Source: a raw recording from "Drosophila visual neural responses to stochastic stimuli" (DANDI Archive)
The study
The authors image neurons of the motion-detection circuit in the optic lobe of living fruit flies viewing visual stimuli. They alter ion channel expression in single cell types to ask how the timing of excitatory and inhibitory inputs sets the speed tuning of motion detection. Tm3 is one of the excitatory medulla inputs to T4, the direction-selective cells for light edges.

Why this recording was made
It is one of many, here a control fly with no manipulation listed; other flies in the set carry RNAi against cacophony or slowpoke in Tm3. Two-photon imaging (930 nm) of Tm3 axons with GCaMP6f, brighter when calcium rises. One grey fluorescence panel. The clip covers 0 to 59.69 s in 195 frames, each averaging 4 raw frames (4273-5052 of 11368), about 0.31 s apart, so faster changes are blurred. Times assume the stated 13 Hz; the series header says 3 Hz, taken to be an error. Frames appear already motion-corrected, so black margins and jumps may occur; bleaching was not corrected. Contrast is fixed; 1 px smoothing; enlarged 2x. Scale, orientation and the stimulus during this clip are unknown. Horizontal stripes or uniform flicker are probably stray stimulus light. The clip was not chosen for its content.

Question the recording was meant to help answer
How does calcium in control Tm3 axons vary over time during visual stimulation, for comparison with flies whose ion channels are altered?

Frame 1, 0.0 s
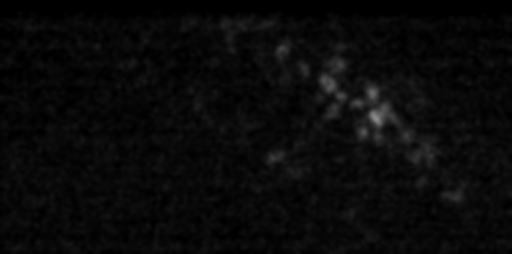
Tm3 axon swellings form a broken oblique band here, each bright patch probably one swelling or a few neighbours, where calcium entry drives transmitter release. The row fits a layered, retinotopic neuropil in which adjacent axons serve adjacent points in visual space. It is probably medulla layer M10, where Tm3 contacts T4 dendrites, though one frame cannot confirm the layer. The few fainter spots off the band could be other parts of the same axons or other Tm3 cells crossing the plane.

From other work, Tm3 is a cholinergic ON cell: brightening reduces inhibition from L1, Tm3 depolarizes, voltage-gated calcium channels open, and the terminal excites T4. Cacophony supplies much of presynaptic calcium current, while slowpoke, a calcium-activated potassium channel, helps repolarize the membrane. Changing either could alter how quickly Tm3's signal rises and decays, and so T4's speed tuning. This control shows those dynamics with no channel manipulation listed.

At this moment GCaMP6f signal is modest and uneven, strongest in one cluster within the band and weaker toward both ends. That could mean local activity differences, but indicator level and focal depth vary too, so only change over time can separate rest from response.

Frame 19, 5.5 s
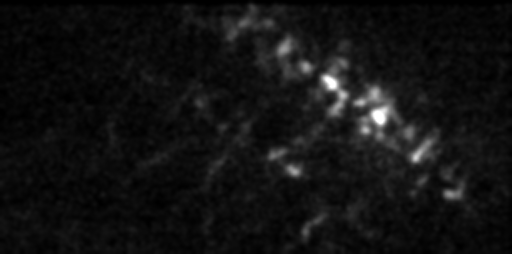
The Tm3 terminals pass from a low-calcium phase into an active one, ending this interval much brighter. They flicker up at 0.6–0.9 s, are nearly dark at 1.8–2.8 s, and from 3.7 s climb in bursts, with peaks at 4.0, 4.9 and 5.5 s and dips at 4.3 and 5.2 s. Because swellings along the whole row fade and recover together, a shared drive is probably depolarizing many columns and opening their presynaptic calcium channels.

The visual scene probably changes at the same time. Fine stripes, perhaps stray stimulus light, run through the dim phase to about 3.1 s; by 3.7 s they are gone and the background begins to rise and fall from frame to frame. An ON cell such as Tm3 would respond more to changing than to steady light.

Brain movement blurs some dim frames, but it is a weaker explanation. When the dim frames are aligned and averaged the same swellings sit in the same places, only fainter, and the fine processes that appear with the bursts, probably axon shafts, may simply be gaining calcium too.

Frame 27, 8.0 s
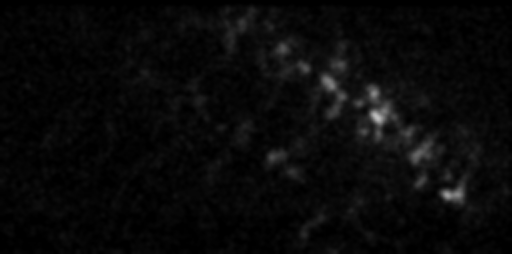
The Tm3 terminals keep gaining and losing calcium in short bursts rather than declining steadily. The central swellings fall by 6.2 s, recover at 6.5 s, rise again at 7.4 s almost to their 5.5 s level, and then drop by nearly half by 8.0 s. Their outlines hold apart from a brief smear at 7.7 s, probably brain movement. The offset pair follows the same course, so the drive is shared. Repeated depolarization is probably reopening presynaptic calcium channels while pumps and buffers clear calcium in between. The background light also varies here and is low at 8.0 s, which fits an ON cell losing its excitation as the scene darkens.

The terminal at one end of the row runs on a different course: it dims at 5.8–6.2 s, doubles by 6.5 s, peaks at 7.1–7.4 s and is still above its 5.5 s level at 8.0 s. Separate columns seeing different local light could explain this. Its V-shaped outline stays sharp while the center falls, so loss of focus is a less likely cause, though one episode does not settle it.

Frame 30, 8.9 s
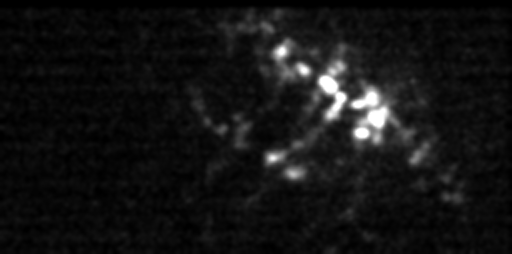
The central Tm3 terminals take up calcium quickly, the clearest response so far. After fading a little further to 8.3 s, they brighten by 8.6 s and much more by 8.9 s, while their outlines stay sharp and in place, so brain movement is a poor explanation. The stray background light was low at 8.0 s and returns as fine stripes appear at 8.3–8.6 s. The likely cause is therefore a step from dark to a brighter scene that depolarizes Tm3 and opens presynaptic calcium channels, probably increasing acetylcholine release onto T4.

The end terminal does the opposite, falling steadily from 8.3 to 8.9 s, while the rod-like terminals beside it rise only briefly at 8.6 s. This makes independent columns more convincing than before, since it fits different light in different parts of visual space, with dimming probably hyperpolarizing those cells. A slight tilt in focus remains possible.

The offset pair brightens with the center, and a thin process now links one of them to the central row, supporting the idea that they belong to the same axons.

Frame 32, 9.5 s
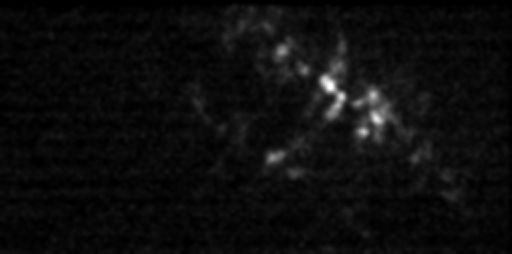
The Tm3 terminals now lose calcium almost as quickly as they gained it, making the rise to 8.9 s a brief transient. The central swellings dim at 9.2 s and again at 9.5 s while staying in place, and most of the offset pair's signal goes with them. The striped background stays at about the same level throughout, so the light has probably not gone off again; Tm3 is more likely responding to the change and then relaxing. In other work L1 signals light steps partly with transient responses [PMC8967382], and Mi1, another ON input to T4, answers light onset with a calcium transient that falls to a plateau [PMC13211874]. Here Tm3 probably repolarizes, presynaptic calcium channels close, and pumps and buffers clear the calcium, reducing excitation of T4. Potassium channels such as slowpoke may help, but this movie cannot isolate them.

The fall may approach the speed limit set by GCaMP6f and frame averaging, and saturation at 8.9 s hides its earliest part.

The central pair stays brightest while neighbouring terminals fade further, perhaps because their inputs differ.

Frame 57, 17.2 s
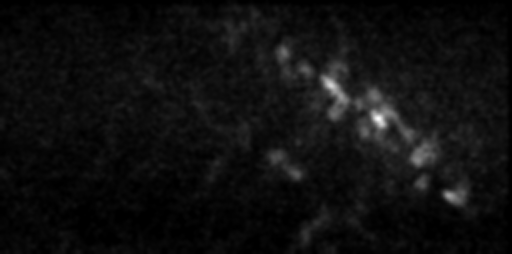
The Tm3 terminals go through a quiet phase of about 4 s and then become active again along the whole row. They sink to a low, nearly flat signal from about 10.5 s, apart from a small rise at 11.1 s, and stay there to 13.2 s. Some of these frames are smeared by movement, but at 12.9–13.2 s the swellings are separable, in place and still weak, so calcium is probably low. The stripes last through this quiet phase and are gone at 13.5 s, when the background starts to fluctuate and the swellings, end terminal and fine processes all return. That fits a switch from steady to changing light, which would repeatedly depolarize an ON cell and open its presynaptic calcium channels.

Once active, the row rises and falls in bursts: up by 14.8–15.1 s, down at 16.0 s, up again by 17.2 s. The center and end terminal share the 16.0 s dip and the 17.2 s peak, so much of the drive reaches many columns. Their match is loose between those times, however, so local differences in light or response remain possible. The 17.2 s frame is smeared, which limits comparison of single swellings.

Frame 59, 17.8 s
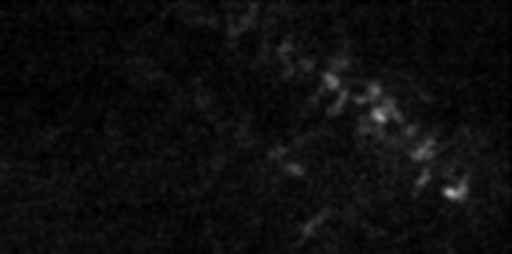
The Tm3 terminals lose calcium along most of the row within about 0.6 s, probably because the shared drive has weakened. The brightest central terminal and its neighbours dim at 17.5 s, and most are lower still at 17.8 s. Blurring cannot explain this, because the outlines become crisper as the signal falls. The background light drops at 17.5 s, so dimming of the scene probably lets Tm3 repolarize; presynaptic calcium channels then close while pumps and buffers clear calcium, reducing excitation of T4.

The end terminal dips at 17.5 s and is bright again by 17.8 s, when the background light has recovered but the center has not. It could be receiving different local light or responding sooner. The elongated central swelling also separates into pieces, but the smear at 17.2 s had merged them, so this is not good evidence of a focal shift.

Thin processes also sharpen despite the lower calcium, including one running from the offset pair toward the row at 17.5 s. They are probably axon shafts, again suggesting that the pair belongs to the same axons.

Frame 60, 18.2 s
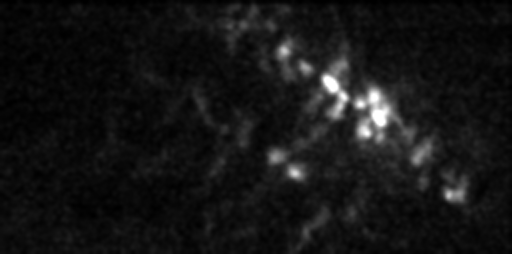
The central Tm3 terminals fill with calcium again within about 0.3 s, reversing the fall to 17.8 s. Several swellings go from dim to saturated, those toward the opposite end of the row from the end terminal brighten too, and the offset pair more than doubles. A rise this fast fits renewed depolarization opening presynaptic calcium channels in many neighbouring columns, probably increasing excitation of T4. The background light had already risen by 17.8 s and stays high, as expected if a brighter scene drives this ON cell. The dark gaps between terminals gain little, so stray light itself cannot explain the rise.

The end terminal joins in, but weakly: having recovered one frame before the center, it gains only modestly now. It therefore does not repeat the opposite change seen at 8.9 s. An earlier response at that end of the row, or different local light there, would both fit.

Swellings beside the brightest terminal change from a faint patch to compact spots, and thin, probably axonal processes appear away from the row. Rising calcium could reveal them, and a small focal shift may add to the jump.

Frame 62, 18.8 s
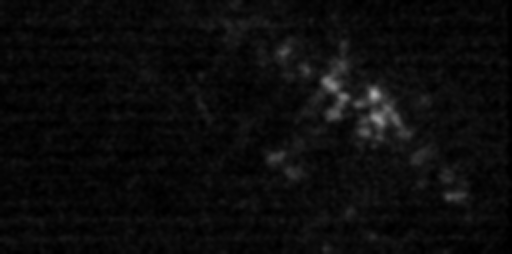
The Tm3 terminals lose calcium along the whole row within about 0.6 s, ending the surge at 18.2 s. Most swellings dim modestly by 18.5 s and much more by 18.8 s, when even the saturated central ones are well below their peak. They stay in place and separable, so blurring alone cannot explain the loss. Stripes return at 18.5 s and the background settles to a steady level, as it did at 8.3–9.5 s, so changing light has probably given way to constant light. Without new brightening, Tm3 repolarizes, its presynaptic calcium channels close and its excitation of T4 falls. No surge follows the start of these stripes, perhaps because the scene was already bright rather than dark just before.

The end terminal and offset pair fall too, which fits a shared loss of drive across many columns.

The slender process beside the central cluster and one central swelling lose less than their brightest neighbour. The slender process has varied little so far, so it is probably a part of an axon whose calcium changes less, rather than a sign of shifting focus.

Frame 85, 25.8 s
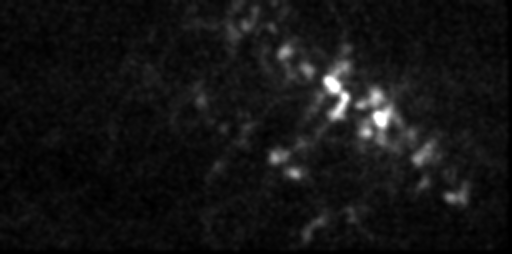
The Tm3 terminals stay quiet for about 4 s and then fill with calcium in steps. From 19.1 to 23.4 s every swelling sits near its lowest level, with one small rise at 22.5 s. The blur in many of these frames does not explain the loss: several frames are readable, and aligning and averaging the quiet frames brings back the same swellings and fine processes in the same places, only weaker. Stripes and a steady background accompany the whole quiet phase, as in the last one. Tm3 is therefore probably near rest under unchanging light, with few presynaptic calcium channels open and little excitation of T4. The slender process stands out because it loses the least.

The stripes are gone by 23.7 s, when the swellings are already crisp but still weak. Calcium then climbs to 24.9 s, slips at 25.2 s and peaks at 25.8 s, when the central swellings saturate as the background brightens. A shared drive is probably depolarizing many columns. The end terminal gains less, perhaps from weaker local input.

By 25.8 s a thin process again joins the offset pair to the central row, strengthening the case for shared axons.

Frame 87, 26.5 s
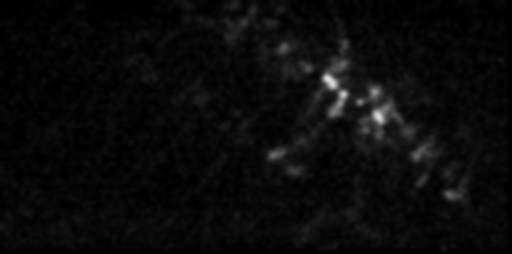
The Tm3 terminals lose calcium along the whole row in about 0.6 s, ending the surge at 25.8 s. They dim a little by 26.2 s and more steeply by 26.5 s, when even the saturated central swellings fall below their ceiling. The center, both ends of the row and the offset pair all decline while the main swellings keep their outlines and nearly their positions, so this is a shared loss of calcium rather than of focus. The background light falls as well, by 26.2 s and further by 26.5 s, so a darker scene has probably removed the drive. Tm3 then repolarizes, its presynaptic calcium channels close and its excitation of T4 drops.

The fall is uneven. One of the offset pair fades by more than half, while its partner barely changes at first and stretches along the process leading toward the row. Thin, probably axonal processes from the central swellings also stay visible. Calcium may clear at different rates in these parts of the axons, or a slight focal shift may add to the loss in some.

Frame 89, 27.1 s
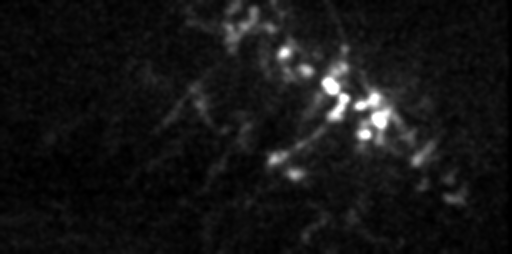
The Tm3 terminals at the row's center refill with calcium within about 0.6 s, reversing the fall to 26.5 s. The central swellings brighten by 26.8 s and several saturate by 27.1 s, while the offset pair and the terminals toward the opposite end gain too. Because the main swellings keep their places and the gaps between them stay dark, renewed depolarization is probably opening presynaptic calcium channels across many columns and raising excitation of T4. The background light jumps at 26.8 s, in the first frame of the rise, which supports a brighter scene as the cause.

The end terminal peaks at 26.8 s and is already falling at 27.1 s, while the center is still climbing. It had also recovered one frame ahead of the center at 17.8 s. Either light reaches its part of visual space earlier or its response is briefer; a tilt in focus is less likely to produce the same order each time.

One swelling goes from a faint patch to a saturated spot, and thin processes, probably axon shafts, appear away from the row, perhaps because they gain calcium too. A small focal contribution remains possible.

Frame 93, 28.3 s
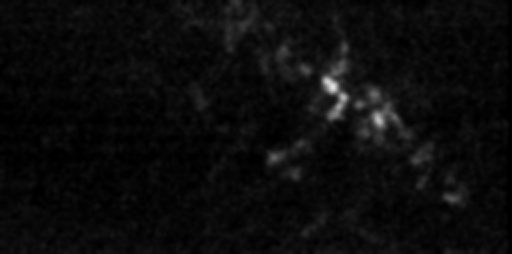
The Tm3 terminals lose calcium over about 1.2 s, more gradually than in the falls after 8.9 and 25.8 s. The smaller swellings in the central cluster fade from 27.4 s, while the brightest central ones stay near saturation, which hides early losses, until they drop sharply between 28.0 and 28.3 s. Most keep their positions and outlines, so the depolarizing drive is probably weakening across columns, letting presynaptic calcium channels close while pumps and buffers clear calcium and T4 loses excitation. The background light declines over the same period, from a high at 27.4 s to a low at 28.3 s, so this slow fall probably tracks a darkening scene rather than GCaMP6f decay alone.

The end terminal falls early, by 27.7 s, and then holds roughly steady while the center catches up. This again fits an earlier or briefer response at that end of the row. The slender process beside the central cluster also falls less than its neighbours, as it did at 18.8 s, and the thread to the offset pair breaks into separate spots as it dims.

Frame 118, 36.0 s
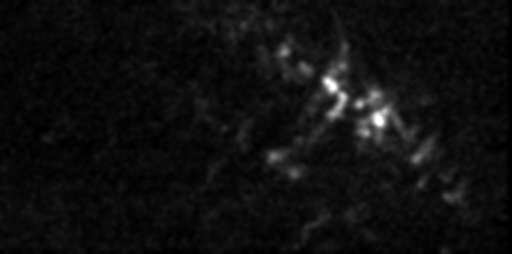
The Tm3 terminals enter another quiet phase and then become active together. They are dim by 28.9 s, as stripes return, and stay low to 33.2 s. The swellings are crisp at 28.9, 32.0 and 33.2 s, so calcium is probably low, with few presynaptic channels open and little excitation of T4; the smear at 30.8 s is a passing movement. The quiet is not complete: the central chain and offset pair brighten briefly at 29.5 s, and more weakly at 30.5 s, although the background stays steady. Locally changing light or spontaneous activity could cause this.

The stripes are gone at 33.5 s, and in that frame the brightest central terminal, the rod-like one and the fine processes all rise, as the background begins to fluctuate. Stripe phases have started about 10 s apart, so a repeating stimulus is the most likely pacemaker.

Recovery is staggered: the brightest terminal leads at 33.5 s, the neighbouring chain follows by 33.8 s, and the row peaks at 35.7 s. Different local input or response speed could do this. The offset pair also swap which is brighter, perhaps from a slight change of plane.

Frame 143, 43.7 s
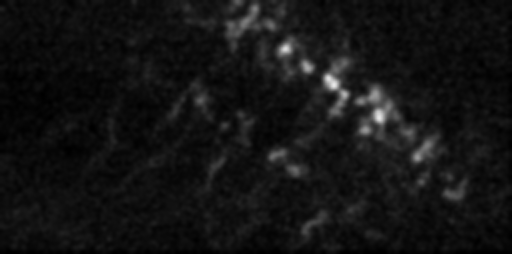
The Tm3 terminals fill with calcium along the whole row in one step, between 36.9 and 37.2 s, then lose most of it by 38.2 s while keeping their outlines. A shared drive probably opened presynaptic channels across many columns, boosting excitation of T4, and then ended. The end terminal stays bright to 38.5 s while the center is dim.

A larger, longer surge follows. As stripes return at 38.5 s after a dark background at 38.2 s, the central cluster more than doubles by 38.8 s and stays saturated to about 39.4 s, then falls by more than half by 40.3 s although the background remains steady. The offset pair follows it; the end terminal instead falls to baseline by 39.4 s. The same order followed the dark-to-striped change at 8.3–9.5 s, so this is probably a repeatable, transient ON response, and columns at the row's end probably see different light or respond earlier.

Smearing around 40.0–40.9 s shows some movement, but by 41.2 s the swellings are separable and weak, and they stay low to 43.4 s. The stripes vanish at 43.7 s, when the whole row, fine processes and background brighten at once.

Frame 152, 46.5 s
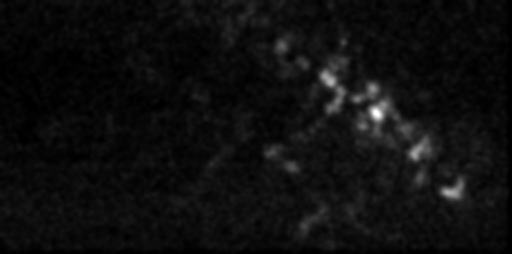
The Tm3 terminals load with calcium briefly and then lose it unevenly. Most central swellings dim by 44.3 s, brighten together at 44.6 s until the central ones saturate, and drop sharply by 44.9 s. A short depolarization shared by many columns probably opened presynaptic calcium channels and then ended, briefly strengthening excitation of T4. The background light is low at 44.9 s, which fits a dimmer scene releasing the ON cells. The swellings keep their places, so most of the drop is probably calcium leaving, though saturation and frame averaging hide its true speed.

After a shared low at 45.8 s the columns diverge. By 46.2–46.5 s the brightest terminal of the central cluster has regained much of its signal, but the chain stays well below its peak, terminals toward the opposite end remain weak, and the end terminal and the rod-like ones beside it become bright, the end terminal reaching its highest level of this interval with a sharp outline. Different local light or response speed along the row could do this. The end terminal also outlasted the center at 38.5 s, again with a sharp outline, so a tilt in focus is a less likely cause.

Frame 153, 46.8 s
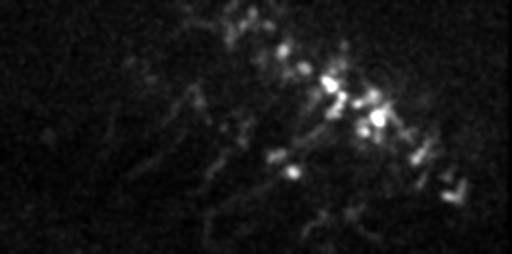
The central Tm3 terminals fill with calcium within about 0.3 s, probably because renewed depolarization opens presynaptic calcium channels and boosts excitation of T4. The chain that had lagged at 46.5 s catches up and partly saturates, as do the brightest terminals beside it, while the gaps between them stay dark, so stray light is a poor explanation. The lag was therefore brief, not a lasting difference between columns. The background light jumps in the same frame, as at 26.8 s, so a brighter scene is the likely cause.

Many long, thin processes, probably axon shafts, also appear well away from the row, along with terminals beyond its opposite end. They came up in the same way at 43.7 s, when the background also jumped, so calcium spreading through more of each axon can explain them. The array shifts slightly between frames and one of the offset pair brightens far more than its partner, so a small focal contribution cannot be excluded.

The end terminal, already bright, stays level as the center surges. It was again ahead of the center, as at 17.8 and 26.8 s, which fits an earlier response at that end of the row.

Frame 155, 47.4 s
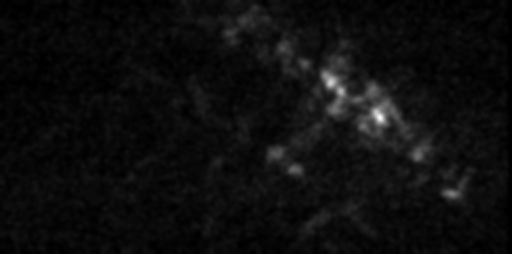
The Tm3 terminals lose calcium along the whole row within about 0.6 s, ending the surge at 46.8 s. Most swellings have already dimmed by 47.1 s, while saturation hides the early loss in the brightest central ones, which are well down by 47.4 s. Because the center, the opposite end and the offset pair all fall, and the background light has dropped by 47.1 s, a darker scene has probably ended the shared drive, so presynaptic calcium channels close and T4 loses excitation.

The end terminal loses most of its signal by 47.1 s and then holds, ahead of the more gradual central fall, in keeping with its earlier timing.

The slender process beside the central cluster stands out at 47.1 s as its neighbours fade, as at 18.8 and 28.3 s; it has changed least in every fall, so it probably carries a smaller calcium signal. Compact swellings become more diffuse by 47.4 s, so slight movement may add to the loss there. The distant axon shafts fade with the terminals, and the offset swelling that surged most falls most.

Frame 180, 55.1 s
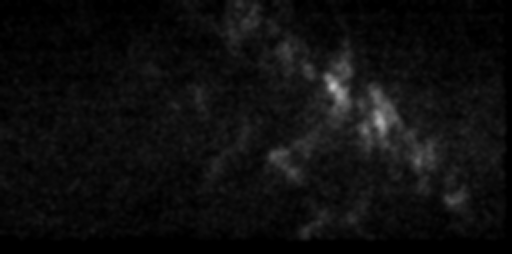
The Tm3 terminals stay active to 48.6 s, fall quiet for about 5 s and then become active again. They peak at 48.0 s, with the center saturating, and lose most of their signal between 48.6 and 49.2 s, as stripes return and the background settles. At 49.8–51.1 s the swellings are weak but crisp and in place, so calcium is low: Tm3 is probably near rest, with few presynaptic channels open and little excitation of T4. Around 51.7–53.2 s they smear as a correction margin appears, but the signal was already low, so movement is not what removed it.

The signal is lowest at 53.5 s. At 54.2 s, with the stripes gone and the background much brighter, the whole row, end terminal and offset pair double, and by 54.5 s the center partly saturates with sharp outlines. They are lower again by 55.1 s, when a smear across the row makes the size of that fall uncertain.

This is another quiet phase of about 5 s with stripes, starting about 10 s after the last, so a repeating alternation of steady and changing light is the likely pacemaker.

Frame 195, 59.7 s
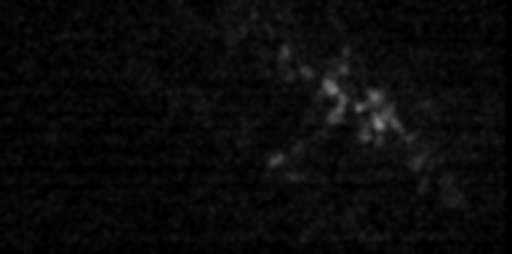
The Tm3 terminals complete another cycle, filling with calcium and then losing it. As the smear clears, swellings brighten along the whole row from 56.0 s, and the central ones remain partly saturated to 57.5 s. A shared depolarizing drive is probably opening presynaptic calcium channels across many columns and exciting T4. The center dims by 57.8–58.2 s, rebounds briefly at 58.5 s with the offset pair, and by 59.1 s the whole row is weak but crisp, staying so at 59.7 s. Calcium is therefore probably low. The strong preceding peak argues against bleaching.

The end terminal peaks with the center at 56.3 s, its brightest moment of the movie, but then falls steeply by 57.2 s while the center stays high. It recovers slightly at 58.2 s and declines to baseline as the center rebounds. As in earlier cycles it runs ahead of the center, so local light or response speed probably differs along the row; its outline is sharp at both high and moderate signal.

Stripes return by 58.8 s, about 10 s after the last onset, with a steady background. A transient ON cell need not stay active in constant light, so low calcium during the stripes is not surprising.

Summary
Tm3 axon terminals form a row of swellings serving neighbouring visual columns, probably in medulla layer M10. From other work, brightening depolarizes Tm3, presynaptic calcium channels open, and acetylcholine release probably excites T4 [PMC5435463]. Here GCaMP6f reports only the calcium step.

The row alternated between quiet and active phases of about 5 s each, repeating every 10 s. Quiet phases coincided with fine stripes and a steady background (to 3.2 s, then from about 8.3, 18.5, 28.6, 38.5, 48.6 and 58.5 s). Active phases came when the stripes were gone and the background fluctuated, probably stray light from a changing stimulus. The brightest central terminal averaged about 2.5 times more signal in active phases. Movement smeared some frames, but averaged quiet frames show the same array in place, so calcium, not focus, explains most of the cycle. Within active phases the terminals gained and lost calcium in under a second, and central signal rose with brighter background in the same or next 0.31 s frame (correlation 0.4–0.5). Strong surges at 8.6–9.2 and 38.8–39.7 s followed a dark background as stripes began, then decayed under steady light. Strong peaks at 56.3–57.2 s argue against bleaching.

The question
The movie answers partly. Control Tm3 calcium follows changing light and is low in what is probably constant light, as expected of a transient ON response. Another control fly showed the same 10 s alternation, with flat quiet phases; a third gave bursts at roughly that spacing. After the surges at 8.9 and 39.4 s, central terminals lost more than half their signal within about 0.9 s.

It cannot give response latency, rise time or decay time, because the stimulus is unknown, frames average about 0.3 s, and bright swellings saturate. Nor can these control flies show what cacophony or slowpoke RNAi changes. That comparison needs stimulus-aligned, motion-checked traces from many flies.

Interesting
1. Tm3 went quiet whenever the background became steady, and surged at stripe onset most clearly when the scene had just been dark (8.3 and 38.5 s) rather than bright (18.5 s). This suggests the terminals report increases in light more than its level. Confidence: high for the alternation, moderate for the cause. Test: align to the stimulus log and compare constant light with flicker.

2. The end terminal was only loosely tied to the center in active phases (correlation 0.4, against 0.9 for terminals at the opposite end). It tended to run about one frame ahead, and it fell while the center surged at 8.9 and 39.1 s. The lead shrinks gradually toward the center, so light may reach those columns at different times, or their response speed may differ. Confidence: moderate that it is real, low for the cause. Test: map receptive fields and impulse responses with volumetric imaging.

3. A thin process links the offset pair to the central row (8.9, 25.8 s), and one of the pair follows the central chain almost exactly (correlation 0.96 in active phases). The pair may be swellings at another level of the same axons, sharing calcium signals. Confidence: moderate to high. Test: label single Tm3 cells and image both sites simultaneously.

